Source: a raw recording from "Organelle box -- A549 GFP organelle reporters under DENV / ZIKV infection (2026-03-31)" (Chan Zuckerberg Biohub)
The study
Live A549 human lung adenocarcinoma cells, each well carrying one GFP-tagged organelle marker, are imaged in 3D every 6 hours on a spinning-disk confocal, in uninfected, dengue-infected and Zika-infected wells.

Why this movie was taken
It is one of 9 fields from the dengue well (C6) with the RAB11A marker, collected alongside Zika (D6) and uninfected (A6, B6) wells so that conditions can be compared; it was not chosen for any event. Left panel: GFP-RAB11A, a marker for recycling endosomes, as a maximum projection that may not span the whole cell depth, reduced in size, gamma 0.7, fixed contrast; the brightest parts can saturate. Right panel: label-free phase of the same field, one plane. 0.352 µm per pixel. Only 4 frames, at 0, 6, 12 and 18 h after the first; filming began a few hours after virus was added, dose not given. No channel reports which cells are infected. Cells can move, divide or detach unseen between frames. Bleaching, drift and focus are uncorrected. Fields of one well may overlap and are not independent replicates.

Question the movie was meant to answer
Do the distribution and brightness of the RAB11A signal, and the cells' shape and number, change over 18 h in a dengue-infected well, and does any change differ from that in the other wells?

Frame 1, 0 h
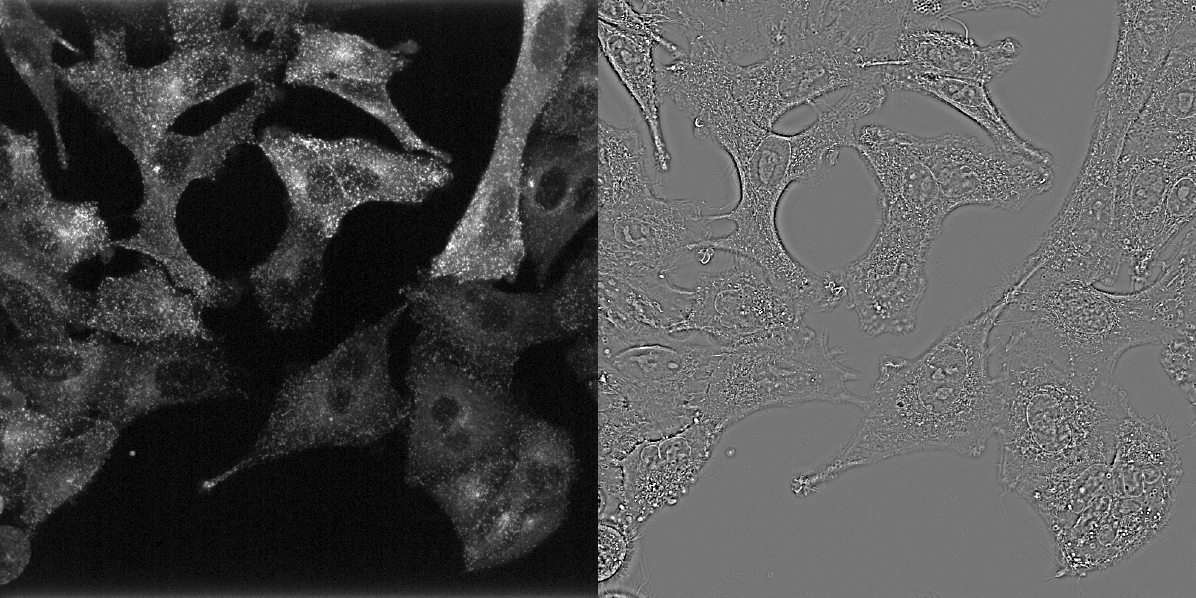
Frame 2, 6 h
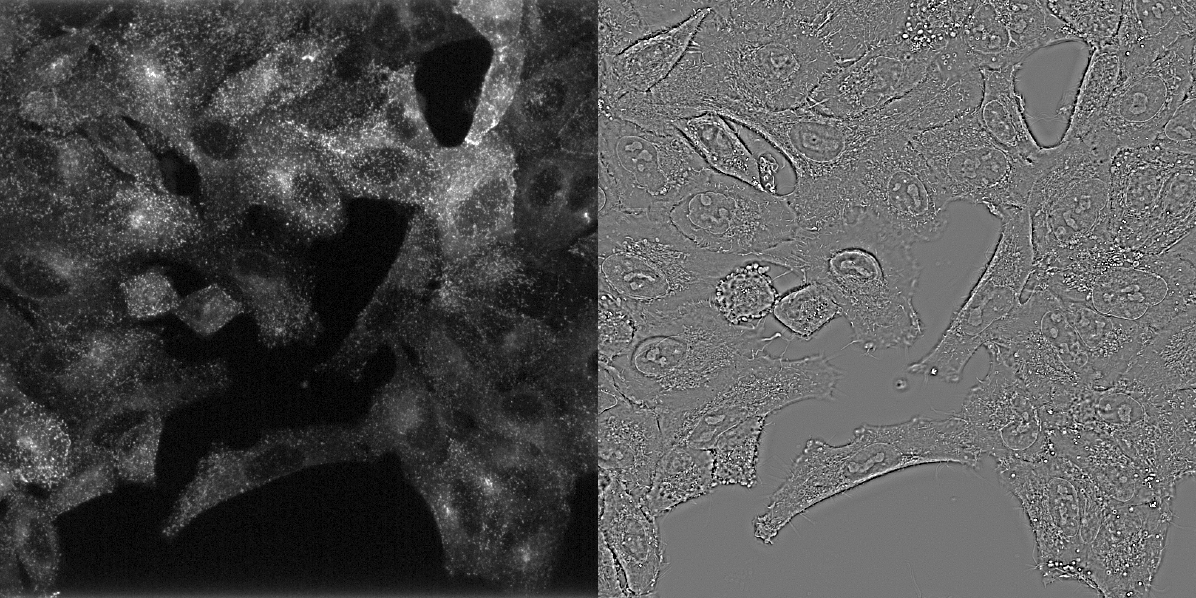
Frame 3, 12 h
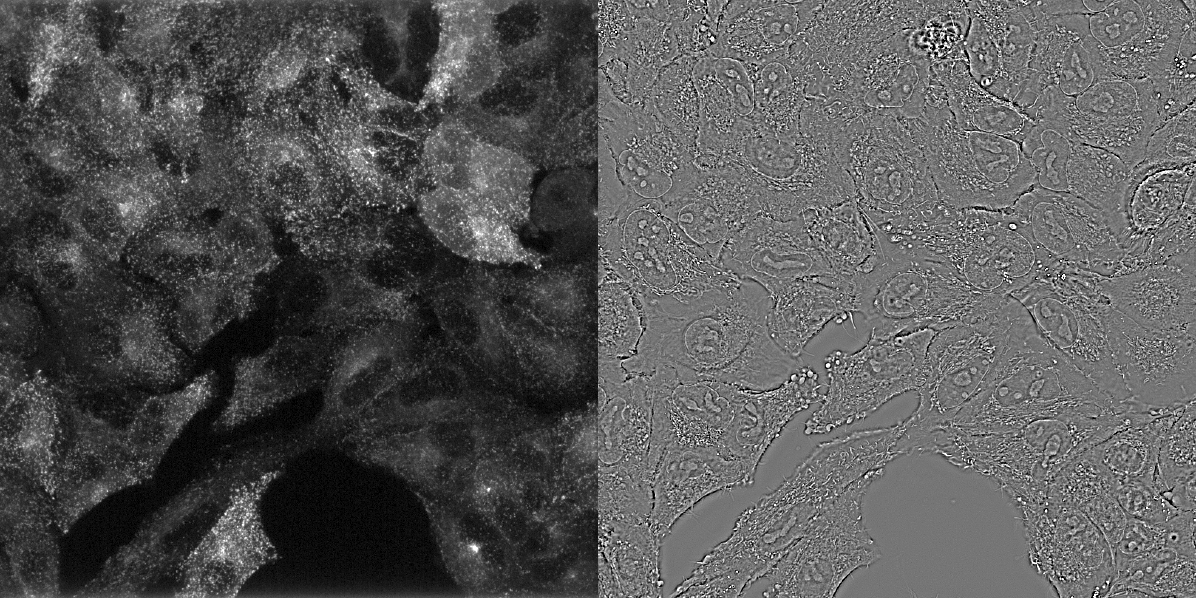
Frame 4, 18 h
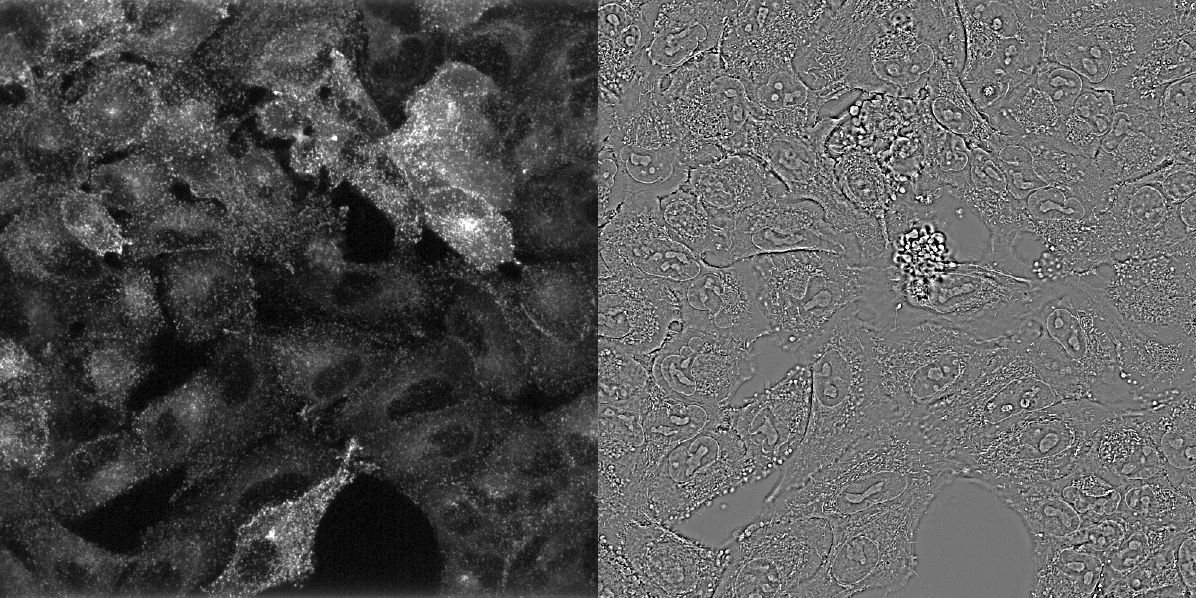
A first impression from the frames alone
RAB11A-positive cell becomes lobed and riddled with round unlabelled holes, with a compact bright RAB11A spot beside one hole. At 12 h this ground held flat cells full of puncta. At 18 h the signal is lobed, partly cut off by dark clefts, and encloses round dark holes that match coarse vacuoles in phase. A bright RAB11A patch lies against one hole. Macropinocytic or endosomal swelling, ER-derived vacuoles as in paraptosis, lipid droplets, or one cell engulfing another could each do this. RAB11A beside a vacuole could mean recruitment to its membrane, or a recycling cluster squeezed between vacuoles. A single late frame cannot separate these.

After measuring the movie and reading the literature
Dark holes in a blistering cell, contents unknown
In one field of the dengue well, a cell carrying a glowing recycling-endosome marker looks lobed and holed at 18 h beside blister-like bodies; the holes contain almost no marker but are not empty in the label-free image, so whether they are blisters, spaces between cells or swollen compartments cannot be told.

First, what the claim needs and lacks. Telling blebs, gaps, vacuoles and engulfment apart needs single z-planes, a death marker and membrane or infection labels; none is available. The test I could run, whether the holes look like bare substrate, came out partly against my first reading.

At 18 h, ground that held flat, puncta-filled cells at 6 and 12 h carries a lobed RAB11A signal with dark clefts, two small round holes and a bright patch beside one. This is seen and is not drift (about 1 pixel).

Of 7 dark areas, 5 reach bare-substrate brightness at their darkest point, but none has a bare-level median, and none is flat in phase. Genuinely flat gaps are detectable elsewhere: 15 in five other movie-frames. So these spaces are nearly free of RAB11A but not simply empty. Unlabelled blebs, vacuoles or phase halos from nearby edges could each give that. The central 1.8 µm hole stays slightly above the bare limit, which blur could also cause.

Phase-bright spheres do not match the holes; phase-dark spaces do match dim RAB11A. A plainly vacuolated cell in DENV_5 gives the same sign, so that does not decide. Its 43 vacuoles are mostly shallower, but 4 are as dark as the target's, and it is a single dim cell.

Bleb-like spheres surround the body, and a large weakly labelled bleb mass lies below it. DENV_5 at 12 h has a like arrangement with bright patches, gone six hours later. I infer a retracting, blebbing, probably dying cell at about 0.5, with vacuoles at 0.25 and overlap or engulfment at 0.2.

The bright patch is one of 22 such clusters in its frame, and uninfected frames have up to 33. No continuous rim was found.

A close match occurs in 1 of 5 other movies, also dengue; looser ones without a patch occur in uninfected and Zika wells. Hole counts at 18 h are 14 in main and 13 in uninfected1_4 by a strict rule, but 26 and 16 by a looser one. One dengue well cannot settle a link either way.

Could display or projection cause it? The lobes and clefts are large and unlikely to be made by it. But a maximum projection merges depths, hiding overlap, and if it does not span the cell it could make a vacuole look as dark as background. Phase is one plane, so the two need not show the same depth. Saturation affects the brightest parts only.

The record has no paper. Closure around dying MDCK cells and dengue-induced A549 death are published; what remains is an ordinary, unexplained single case.

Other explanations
(a) Intracellular vacuoles (macropinosomes, endosomes, dilated ER), at least for the two round holes: 0.25. For: compact shape, dark-rimmed phase bodies at both, structured phase inside. Against: the 43 vacuoles of the honeycomb cell in DENV_5 are mostly less dark (median minimum 5.45), though 4 of 43 fall below 3.3 and that cell is dim, median 8.3; no continuous rim. One control cell is weak evidence.
(b) Overlap or engulfment of a blebbing neighbour: 0.2. For: a rounded body with a bright phase edge within the lobed signal. Against: nothing decisive; needs z-planes.
(c) Lipid droplets: 0.05. Against: phase-bright spheres are not GFP-dark.
(d) A dengue effect, cutting across these: not shown and not excluded. Strict hole counts at 18 h: main 14, DENV_5 5, uninfected1_4 13, uninfected2_1 8, uninfected1_2 0, Zika 12. Looser counts: main 26, Zika 22, uninfected1_4 16, uninfected2_1 14. The main movie is highest both times, so the similarity of 14 and 13 depends on the threshold.
(e) Drift or registration artefact: unlikely.

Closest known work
Nearest: PMC7810754 (opened in passages). Neighbours of dying MDCK cells close the extrusion site with lamellipodia and actomyosin cables. Same in outline only: a dying cell, then closure. Differs: actin imaging, MDCK, mostly laser-induced death, no RAB11A or virus. Left as new: only an unlabelled description of RAB11A around one such body, with one close match.
PMC3817122 (opened in passages): dengue-infected A549 cells die (4.1% at MOI 0.5, 16.2% at MOI 5, sub-G1). Population assays, no RAB11A imaging.
PMC7508361 (opened in passages): Zika-infected myoblasts show paraptosis-like vacuolation; bears on the vacuole rival, different virus and cells.
PMC9124743 (opened in passages): coronavirus infection compacts the pericentrosomal Rab11 compartment, with Rab11 and M protein in vesicular and vacuolar structures; different virus and cells.
PMC5261003 (not opened): Rab17 after efferocytosis in macrophages; distantly relevant.

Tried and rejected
My own claim that the holes are empty gaps: rejected, 0 of 7 flat in phase and 0 of 7 medians at bare level; my by-eye description of smooth, substrate-like clefts did not survive measurement. Phase-bright spheres as the holes: no association. Continuous RAB11A rim: none. Bright patch as exceptional: one of 22. Equal hole counts as proof of no dengue link: threshold-dependent (14 against 13 strict; 26 against 16 loose). Holes in coarse phase (strict) peak at 5 in main, 4 in an uninfected frame (gaps beside rounded cells by eye), 3 in Zika. The first phase-roughness threshold was too loose and the smoothed one still mixes rounded and blebbing cells, so matches were judged by eye, not blind.

